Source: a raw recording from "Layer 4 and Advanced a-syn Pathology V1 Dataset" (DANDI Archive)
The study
Alpha-synuclein preformed fibrils, which seed Lewy-like aggregates, were injected into mouse primary visual cortex (V1), and neuronal calcium was imaged there in vivo: in layer 4 at 3-6 months after injection (Scnn1a-Cre:GCaMP8s mice) and at a late stage, 11-13 months (Thy1-jRGECO1a mice).

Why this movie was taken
It is one of many runs collected to follow V1 activity; this is a spontaneous run, with no stimulus described, in live Thy1-jRGECO1a mouse 1160, 13 months after injection. The file does not say whether this mouse got fibrils or was a control. Two-photon imaging; jRGECO1a, a red calcium indicator in excitatory neurons, brightens when they fire and does not label aggregates. Left: fluorescence, fixed contrast. Right: dF/F of the same field against each pixel's 30th percentile in the clip, 0% (black) to +41% (white); fine speckle is noise and embossed edges are tissue motion. The clip is a 59.6 s excerpt (raw frames 589-1188 of 3000, 10 Hz); 4 raw frames averaged per frame, 0.4 s apart, 150 frames. Frames were rigidly aligned (largest shift 7 px) and smoothed in time and space, so brief events are blurred; bleaching is uncorrected. Spatial scale and depth are not given; orientation may be rotated or mirrored.

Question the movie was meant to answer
What spontaneous calcium activity, if any, do excitatory neurons in this V1 field show over about a minute, and can it be told apart from noise and tissue motion?

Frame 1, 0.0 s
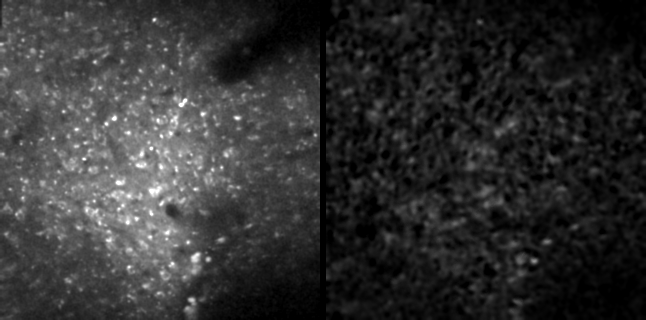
Excitatory neurons of mouse V1 fill this field, packed in a dense mesh of their own dendrites and axons and fed by blood vessels, which probably account for the dark elongated band and the small dark round gap, since blood carries no indicator. When a neuron spikes, voltage-gated channels admit calcium, which binds jRGECO1a and brightens it; pumps and exchangers then clear the calcium over a fraction of a second to seconds. Without a stimulus, such firing would come from recurrent cortical and thalamic drive and would vary with arousal. Alpha-synuclein aggregates can disturb synapses and excitability, but the indicator does not show them, and this mouse's treatment is unknown.

At the start the network looks mostly quiet. The many compact bright spots show standing fluorescence, not firing: some may be somata, others indicator held in lysosomes, as reported for jRGECO1a after long expression, or lipofuscin in an old brain. Against each pixel's baseline, the tissue shows only weak, patchy elevation, slightly stronger in the central neuropil and at a few spots beside the dark region along the lower edge. That could be low-level neuropil calcium, early unbleached signal or slight tissue displacement; one frame cannot separate them, and no cell stands out as clearly active.

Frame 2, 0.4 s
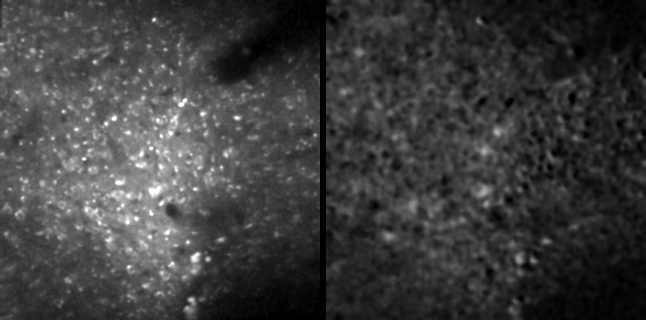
The excitatory network may be starting a weak, shared rise in calcium. Within 0.4 s, dF/F lifts modestly and broadly through the neuropil on the side away from the elongated dark band and into the centre, while a few compact spots near the small dark gap rise further above it. A diffuse lift like this is what many dendrites and axons would give if they received synaptic drive together, as in the slow, synchronous fluctuations known from resting cortex. The compact spots could be somata or thick dendrites that fired a few spikes.

Motion is a serious rival. On the opposite side of the field the tissue shows sharper dark pits, suggesting a local shift or focus change that rigid alignment cannot remove, and at least one rising spot sits on a cluster that was already bright. The increase is also small and one frame old, so I would call it possible activity; a calcium transient should outlast this frame and decay smoothly.

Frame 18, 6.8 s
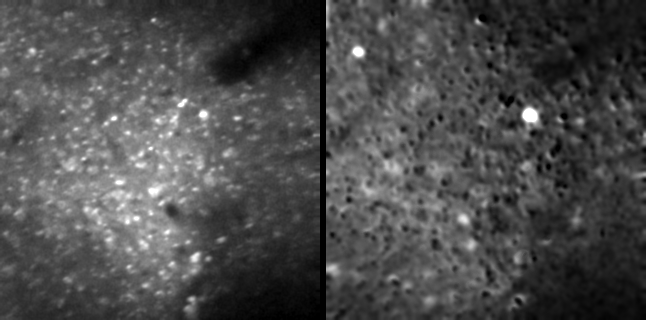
Individual excitatory neurons are now firing, each on its own schedule. The cluster beside the small dark gap brightens at 1.6 s and is back near baseline by 2.4 s, so part of the earlier rise there may have been real. At 2.4 s two neighbouring cells, a cell near the elongated dark band and two in the far corner join in. One neighbour is gone by 3.2 s; the other peaks at 2.8 s, over 50% above its baseline, and mostly fades by 3.6 s. The band cell is gone by 4.8 s.

The brighter corner cell stays high through 6.8 s, dipping near 4.0 s. In V1 of other Thy1-jRGECO1a mice the signal halves within about 0.2 s of the last response (PMC6181368), so this cell is probably spiking repeatedly. Another neuron brightens from 3.6 s, is back at baseline by 5.2 s and fires again about as strongly at 6.4-6.8 s, consistent with separate bursts. Motion would not readily make such round, isolated increases recur in place.

The shared neuropil rise I suggested fades by 2.4 s and partly returns at 4.4 s with little blur, so shared drive remains possible. Its larger return at 6.8 s comes with clearly blurred structure and dark pits, so defocus may explain much of that one.

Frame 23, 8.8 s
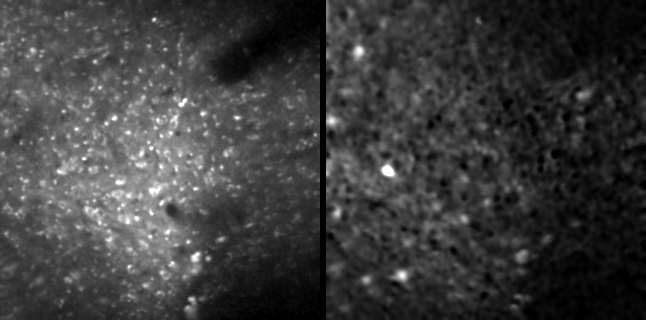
Excitatory neurons keep firing in turn rather than together, and one now fires again. The strongly active cell of 6.8 s weakens at 7.2 s and is near baseline by 7.6 s, a decay expected of jRGECO1a once a burst ends. As it fades, a neuron several cell diameters away brightens briefly, and two neighbours near the small dark gap rise, stay high to 8.0 s, then fade together. That plateau suggests continued spiking, and their overlap could mean shared input, though one episode cannot show it. From 8.0 s the neuron that peaked at 2.8 s returns in the same place, reaches about 70% above its baseline at 8.4 s and is still that bright at 8.8 s. This recurrence at one soma-sized spot is good evidence of separate bursts. A pair near the lower edge joins it from 8.0-8.4 s. The corner cell is finally dimming.

The broad neuropil elevation falls by 8.8 s just as fine cell outlines sharpen, which strengthens the defocus explanation, although a real drop in synaptic drive could contribute. The somatic transients rise and decay at different times under that same shift, so motion alone explains them poorly.

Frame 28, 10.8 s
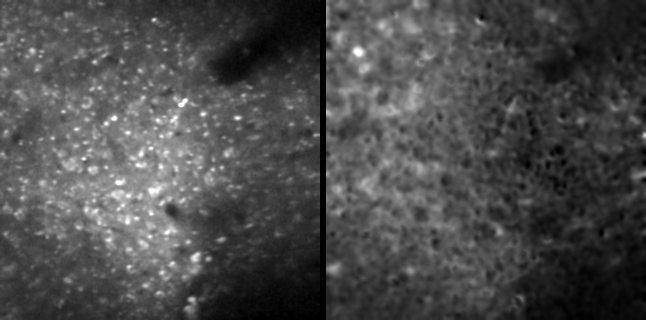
Excitatory neurons continue to fire mostly in sequence. The strongest cell at 8.8 s weakens at 9.2 s and is near baseline by 9.6 s, and the pair near the lower edge fades too. A neighbour of the strong cell rises at 9.2 s and holds a moderate plateau through 10.4 s, probably from repeated spikes. At 10.0 s a cell near the small dark gap brightens briefly, as does one at the field's edge, slightly offset from the edge spot of 8.8 s and so probably its neighbour. The corner cell fades by 10.0 s, then returns in the same place at 10.8 s, so it fires in separate bouts.

The neuropil then lifts broadly from 10.4 to 10.8 s, leaving small round areas dark, perhaps silent somata among active dendrites and axons. Fine structure blurs as well, so defocus remains a rival; a movement with arousal could produce both. The plateau cell and edge cell drop abruptly during this shift, so their last decline may be partly loss of focus rather than calcium clearance.

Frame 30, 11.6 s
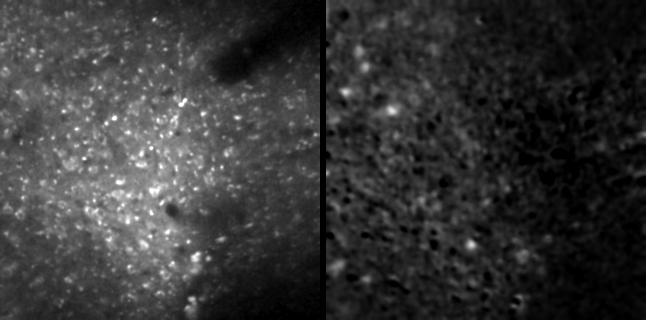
Excitatory neurons near one another now fire in overlapping transients. The cell that was brightest at 10.8 s stays high at 11.2 s, then loses most of its signal by 11.6 s, while its dimmer neighbour fades less. At 11.2 s two more cells in the same part of the field rise abruptly from near the surrounding level. Both are equally bright at 11.6 s; because jRGECO1a halves within about 0.2 s in this mouse type (PMC6181368), that suggests further spikes, or smoothing across frames. Shared input could explain these nearly simultaneous onsets, but so could chance.

The broad neuropil lift weakens only slightly by 11.2 s and collapses by 11.6 s, as fine structure sharpens and dark pits spread. Refocusing probably contributes, but it should brighten the standing bright spots, which instead dim slightly, so synaptic drive has probably dropped too. The falling background also exaggerates the fading of cells, since each includes surrounding signal. Yet a neuron near the small dark gap brightens from 11.2 to 11.6 s against that fall. It is one of the two neighbours that fired at 7.2-8.0 s, and its return argues for its own calcium influx rather than a field-wide shift.

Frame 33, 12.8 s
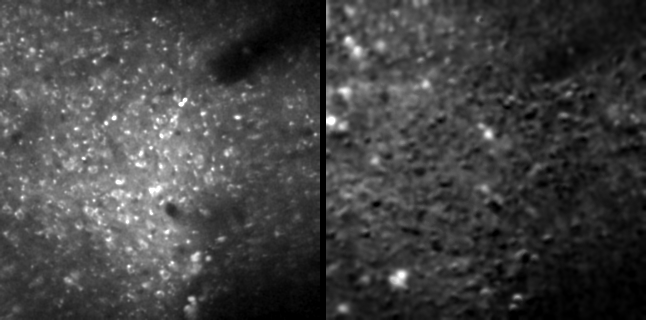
Excitatory neurons now fire in a denser group of overlapping transients. At 12.0 s one cell brightens and a compact signal in the lower part of the field, opposite the elongated dark band, begins to rise. By 12.4 s it is strongly bright, also in raw fluorescence, and has two lobes, so two touching neurons are probably firing together; one of them was in the lower-edge pair of 8.4 s. It holds to 12.8 s, suggesting several spikes. A cell at the field's edge keeps climbing, and a chain of neighbours changes membership: the earlier one fades as two beside it strengthen. The cell bright at 11.6 s loses most of its signal by 12.0 s, and the one near the small dark gap is gone by 12.4 s.

The neuropil lifts by about 5% from 12.4 s. Unlike the rise at 10.8 s, fine structure stays just as sharp, and the vessel-like gap hardly brightens. Shared synaptic drive is therefore the likelier cause, coming as many cells fire. Embossed edges show a small sideways shift too, which could disturb single spots but hardly raise the whole field. The central pair sits among standing bright spots and is the least secure.

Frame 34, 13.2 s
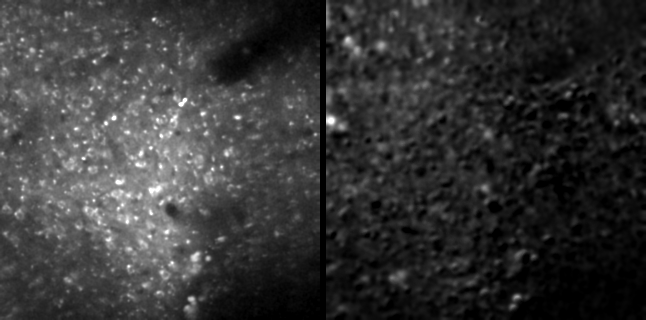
The dense bout of firing ends for most of these excitatory neurons, and pumps and exchangers are probably clearing their calcium. Within 0.4 s the strongly active lower pair falls to a faint patch, losing far more signal than the tissue around it. Defocus or a shared background drop therefore cannot easily account for all of its decline, and the speed is plausible for jRGECO1a after a brief burst. The central pair and several cells on the side away from the dark band also drop sharply. The cell at the field's edge stays strongly bright while its neighbour fades, so it is probably still spiking or began from a higher peak that the display clips.

The broad neuropil lift collapses at the same time, by about 5%, while fine structure stays equally sharp. Synaptic drive ending together across many dendrites and axons fits this best. Dark pits and embossed edges persist, but a sideways shift alone would move signal rather than remove it across the field. In this it differs from the rise and collapse around 11 s, where focus clearly changed. A small change of depth without visible blur cannot be excluded.

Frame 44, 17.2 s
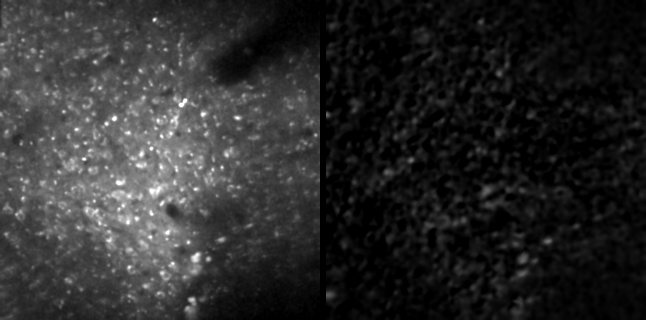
Firing in this population thins to a few excitatory neurons, then reaches its quietest state so far. The edge cell dims stepwise through 14.4 s, so calcium clearance explains it better than a single focus jump. The neuropil lifts again by about 5% at 14.0-14.4 s, still in focus, and the lower pair brightens slightly with it; both have faded by 15.2 s.

Beside the elongated dark band, a streaked signal appears at 14.0 s and holds at 14.4 s. Its parallel strands at a probable vessel edge suit tissue displacement, but a fainter rise stood in the same place around 9 s, so an active cell or process is the better reading. The round signal just away from it from 15.2 s is more convincing as a neuron: it stays in place, weakens by 16.4 s and is gone by 17.2 s. Two well-separated neurons are rising at 16.0 s and stronger at 16.4 s, while the neuropil is steady, which favours independent spiking. One is the neuron that fired strongly at 2.8 and 8.4 s.

By 17.2 s these transients and the neuropil signal have vanished together. Fine structure stays as sharp as before, so a focus change is a poor explanation and a shared fall in drive is likelier, although a small sideways shift accompanies it. Weak firing could still be hidden.

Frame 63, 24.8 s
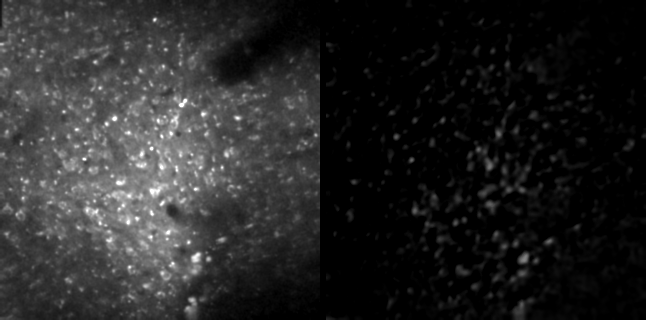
Excitatory neurons resume sparse, staggered firing, led by one strong burst. From 18.4 to 19.6 s only weak, scattered rises appear, including one beside the small dark gap that does not last. A neuron near the field margin then brightens from 20.0 s, peaks about 60% above its baseline at 20.4 s, is halved by 20.8 s and gone by 21.2 s, as expected after one brief burst. As it fades, another on the side away from the dark band rises, peaks at 21.2 s and is near baseline by 22.4 s. A close neighbour of the margin cell, faintly raised from 20.8 s, is brightest at 22.0-22.4 s; it had also fired at 16.4 s. Activity thus passes between individuals rather than recruiting the population together.

The neuropil peaks with the margin cell at 20.4 s, falls by 21.6 s, rises again at 23.6 s with honeycomb-like edges and dark pits, then disappears by 24.8 s. Sharpness changes little through these swings, so shared synaptic drive probably contributes, while a sideways shift explains the edges and pits. What remains at 24.8 s is mainly fine flecks, many on standing bright spots, where good focus and a small shift would raise signal without calcium entry. They are not good evidence of firing.

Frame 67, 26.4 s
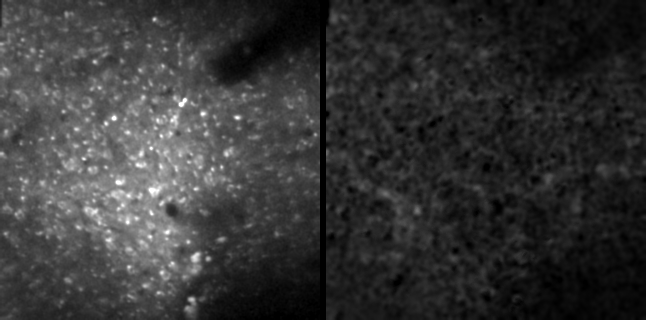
The population stays largely quiet, with one plausible firing neuron, before the tissue's optical state switches again. Near the field's corner, a round spot appears at 25.2 s, is brightest at 25.6 s, fades by 26.0 s and is lost in the background by 26.4 s. That is about the time course of a jRGECO1a transient after a short burst, and the tissue around it barely changes as it rises, so calcium influx in one cell is the likeliest cause. The same spot, nearer the corner than the long-active corner cell, was bright at 2.4-4.0 s, which strengthens that reading.

The flecks on standing bright spots hold their places through 26.0 s, weakening only gradually. None shows a separate rise and decay, which supports sharper focus rather than firing. At 26.4 s they vanish together as diffuse signal fills the neuropil and dark pits replace some of them, while fine cell outlines soften in fluorescence. Movement back out of focus explains that reversal best. Shared synaptic drive could add to the lift, and a faint streak of stronger neuropil away from the dark band might be local activity, but one frame cannot establish either.

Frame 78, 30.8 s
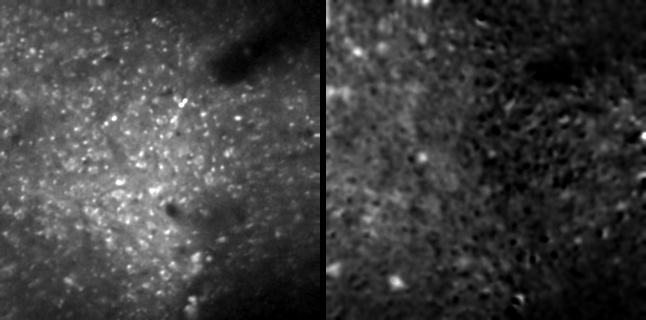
Excitatory neurons return to staggered firing after a lull, mostly on the side away from the dark band, and several are cells that fired before. At 27.2 s pits and flecks fill the field, so little there can be called firing. At 28.0 s a close pair near the corner brightens, one of them the spot active at 25.6 s. A separate neuron lower on that side, half of the touching pair of 12.4 s, is bright by 27.6-28.0 s. The corner pair then gives way to neighbours. One, which also fired at 12.4 s, peaks near 29.2 s and is largely gone by 30.0 s. Another, the long-active corner cell of the first 13 s, dims and brightens again at 30.8 s. The lower neuron weakens at 28.4-29.2 s, peaks in a second burst at 30.4 s and is already falling at 30.8 s, when a further neuron has appeared toward mid-field.

The neuropil rises on this side while pits persist toward the dark band and the tissue stays blurred. Regional synaptic drive is possible, but uneven tissue movement fits at least as well. The bright signals at the field edge near the dark band at 30.8 s were seen there before only in blurred spells, so they are probably movement; the 29.2 s spot beside the standing bright pair is insecure too. The round, recurring transients are the firmer evidence of spiking.

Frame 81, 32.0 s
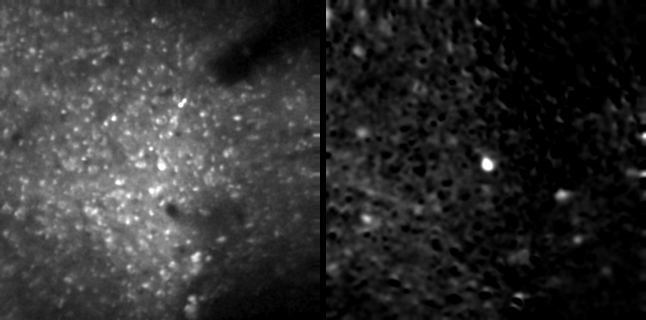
Excitatory neurons pass activity on again, ending with one strong transient mid-field, several cell diameters from the small dark gap. The lower neuron, whose second burst was already falling at 30.8 s, is lost in the background by 31.2 s, and the cell toward mid-field fades to nothing by 31.6 s, as calcium clearance after brief firing would give. At 31.2 s a cell opposite the dark band and two beyond the gap brighten; these peak at 31.6 s, about 40% above baseline, then weaken. The mid-field cell appears at 31.6 s and climbs to the display limit by 32.0 s, brightening in raw fluorescence too, so repeated spiking is likely. A fainter neighbour beside the standing bright cluster rises and falls within 0.8 s, where a spot brightened at 1.6 s, and is less secure.

The neuropil darkens from the dark-band side across the field, while fine spots soften and pits spread. Standing bright spots and the vessel-like gap darken as well, so uneven movement out of focus probably dominates, though synaptic drive may have fallen. That loss cannot produce the strong cell's rise, but it may hasten the others' fading.

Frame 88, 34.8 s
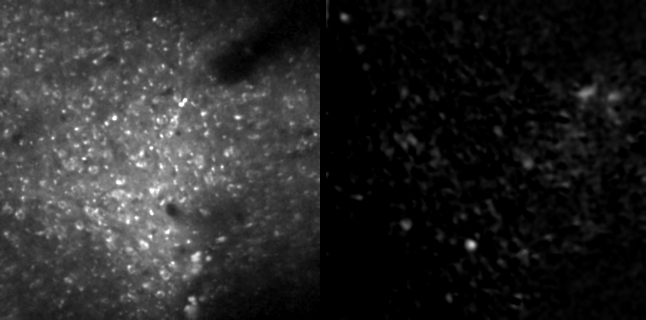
Two excitatory neurons on the side of the small dark gap away from the elongated band now carry the clearest activity, and their signals outlast a large tissue shift. The strong cell of 32.0 s weakens by 32.4 s and is lost by 32.8 s, as expected after a brief burst. One successor appears at 32.4 s, reaches the display limit by 32.8 s, brightening in raw fluorescence too, and fades only slowly from 34.0 s. It is the near-gap neuron that fired at 8.0 and 11.6 s. The second emerges at 32.8 s, is clearest at 34.0–34.4 s and dims by 34.8 s. Such prolonged signals suggest repeated spiking, with different peak times.

The neuropil lifts at 32.8 s, then collapses by 34.4 s as ring-shaped somata sharpen, probably cytoplasm around indicator-poor nuclei. Refocusing explains much of that fall, since standing bright spots brighten as the neuropil dims, but not two compact signals persisting through it. Two patches beside the dark band at 34.8 s may be new firing. One stands where a signal appeared at 14.0 s, which favours an active cell or process, though diffuse signal around them leaves movement possible.

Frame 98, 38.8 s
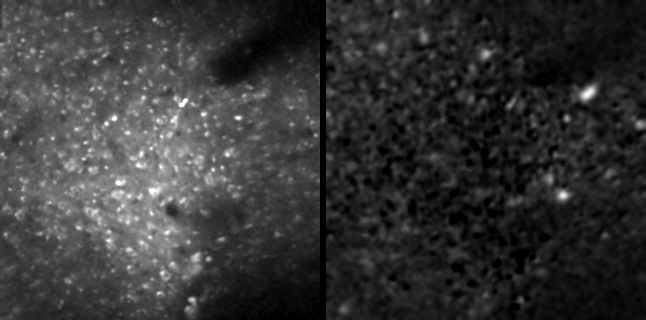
Excitatory neurons continue to fire in turn, and activity now moves to the dark-band side of the field, largely through cells that have fired before. The two cells active beyond the small gap fade, one by 35.6 s and the stronger by 36.0 s, as calcium clearance would give. Between the gap and the dark band, the neuron that flashed at 7.2 s peaks at 35.2 s, is lost at 36.0 s, peaks again at 36.8 s and fades gradually through 38.0 s. Two bursts are likely, although streaked tissue displacement at 36.0 s may have hidden part of the signal. Another neuron, on the dark-band side of the gap and several cell diameters from it, rises at 38.0 s and peaks at 38.4 s beside a weaker neighbour; it had also fired at 31.6 s.

Of the two patches by the dark band, one dims by 36.0 s, disappears, then returns in place at 38.0 s and becomes very bright at 38.8 s. That recurrence favours repeated firing, perhaps in a soma or thick process, over movement alone.

The neuropil rises gradually from 36.8 s, but pits spread and fine structure blurs by 38.8 s, so defocus probably contributes. Weaker spots appearing then are less secure.

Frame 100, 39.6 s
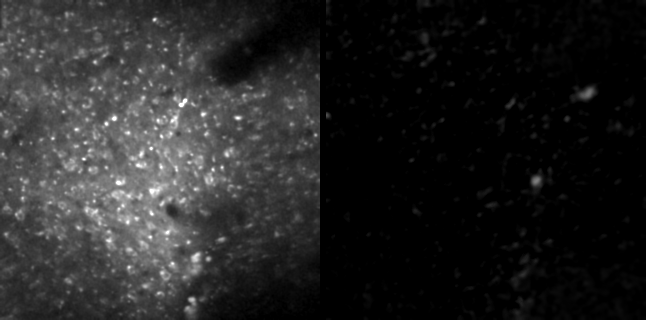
Excitatory neurons hand activity on once more while most of the diffuse signal disappears. The strong cell on the dark-band side of the gap falls sharply by 39.2 s and is lost by 39.6 s. As it fades, a nearby neuron appears weakly at 39.2 s beside the earlier faint neighbour, then becomes the clearest round signal at 39.6 s. It rises as its surroundings darken, which favours calcium influx, though sharper focus may add to it. The patch by the dark band outlasts the same drop but dims by 39.6 s, consistent with slow clearance after repeated firing.

The neuropil falls to near baseline in two similar steps. The first, by 39.2 s, comes with almost no sharpening, so reduced synaptic drive is the likelier cause; ring-shaped somata sharpen mainly in the second, to which refocusing probably adds. Refocusing alone should have brightened the standing bright spots, as it did at 34.4 s, but here they dim slightly. The background fall may also hasten the loss of weaker cells opposite the dark band. The remaining flecks are not convincing firing.

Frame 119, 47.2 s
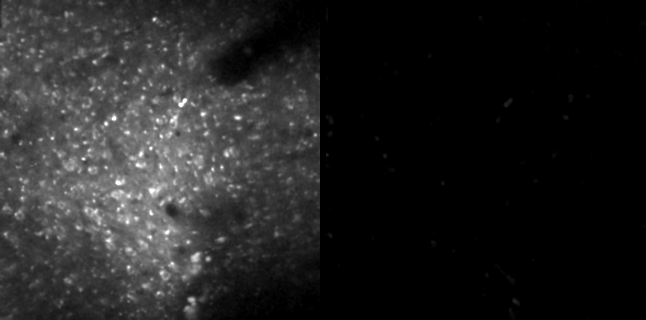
A few excitatory neurons keep firing singly and repeatedly, then the field falls to its darkest state so far. The two signals of 39.6 s are lost by 40.8 s, consistent with calcium clearance. By then a mid-field neuron several cell diameters from the small dark gap has reached the display limit. It is the same neuron that fired at 32.0 s, so this is a second strong burst. It is only a faint spot by 42.0 s.

The spot nearest the field's corner, raised at 40.4-40.8 s, returns much more strongly in the same place, peaking at 44.0-44.4 s and fading by 44.8-45.2 s while the neuropil is almost dark. Focus change would not readily single out one cell, so a further bout of spiking is likely; the spot has already fired several times. Near the gap, on the side away from the dark band, the neuron of 32.4-35.6 s fires again, peaks at 45.6 s and is gone by 46.4 s.

Flecks at 42.0 s and streaks at 43.2 s look like tissue movement. The neuropil rises about 5% at 45.6 s, most clearly opposite the dark band, then falls steeply by 46.8 s. Fine structure stays equally sharp throughout, so shared synaptic drive is the likelier cause. Because bleaching pushes tissue below baseline, the final darkness does not prove silence.

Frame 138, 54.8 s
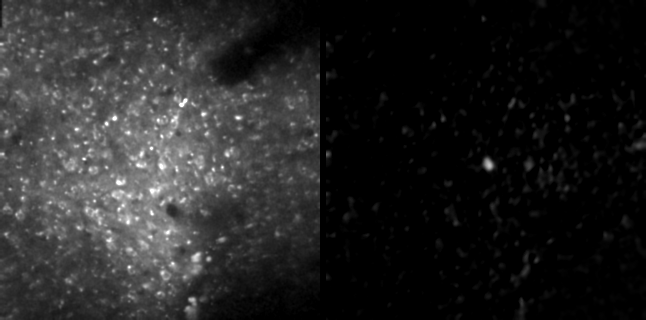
One excitatory neuron becomes clearly active in an otherwise quiet population, and it is one that has fired strongly before. Lying mid-field between the small dark gap and the standing bright pair, at the place active at 32.0 and 40.8 s, it is not distinguishable at 52.4 s, visible by 53.2 s, strongly bright at 53.6 s, and as bright or slightly brighter at 54.8 s. A single brief burst should have decayed noticeably over 1.2 s, so continued or repeated spiking probably keeps calcium entering. The surrounding signal changes meanwhile while the soma-like spot stays compact and in place, so movement is a poor explanation. The repeatedly active spot nearest the corner opposite the dark band also returns at 53.2-53.6 s and is gone by 54.8 s; a brief burst is plausible. The lower pair of 12.4 s brightens weakly at 52.8 s.

The neuropil rises at 49.6 s, is nearly dark at 51.2 s and returns at 52.4-52.8 s. Fine structure softens with both rises, which favours focus change here, although shared synaptic drive could contribute. The flecks toward the dark-band side at 54.8 s also suit tissue movement. Bleaching may now hide weaker firing.

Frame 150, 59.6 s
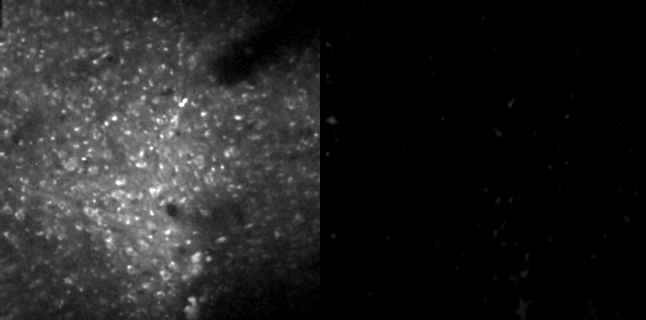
The excitatory neurons fire a few last separate transients before the field goes almost dark. The mid-field cell leaves only a faint spot at 55.6 s and is lost by 56.4 s, so its prolonged firing has probably ended and calcium is being cleared. Meanwhile, a neuron near the field edge on the dark-band side and a weaker one across the field appear at 55.6 s and are gone by 56.4 s, which fits brief bursts.

Opposite the dark band, a neuron that fired at 2.8, 8.4 and 16.4 s emerges again at 57.2 s, peaks at 57.6-58.0 s about 30% above baseline, is faint by 58.8 s and is gone at 59.6 s. Neuropil around it rises about 5% and falls too. Fine structure stays sharp meanwhile, so local synaptic drive is the likelier cause; the cell's much larger rise points to its own spiking.

Across the minute, then, activity is sparse and staggered, recognisable as compact transients, and carried partly by the same few neurons firing again. Some shared neuropil changes come with blur and cannot be trusted; others occur in focus and are probably shared drive. Bleaching makes the final darkness poor evidence of silence.

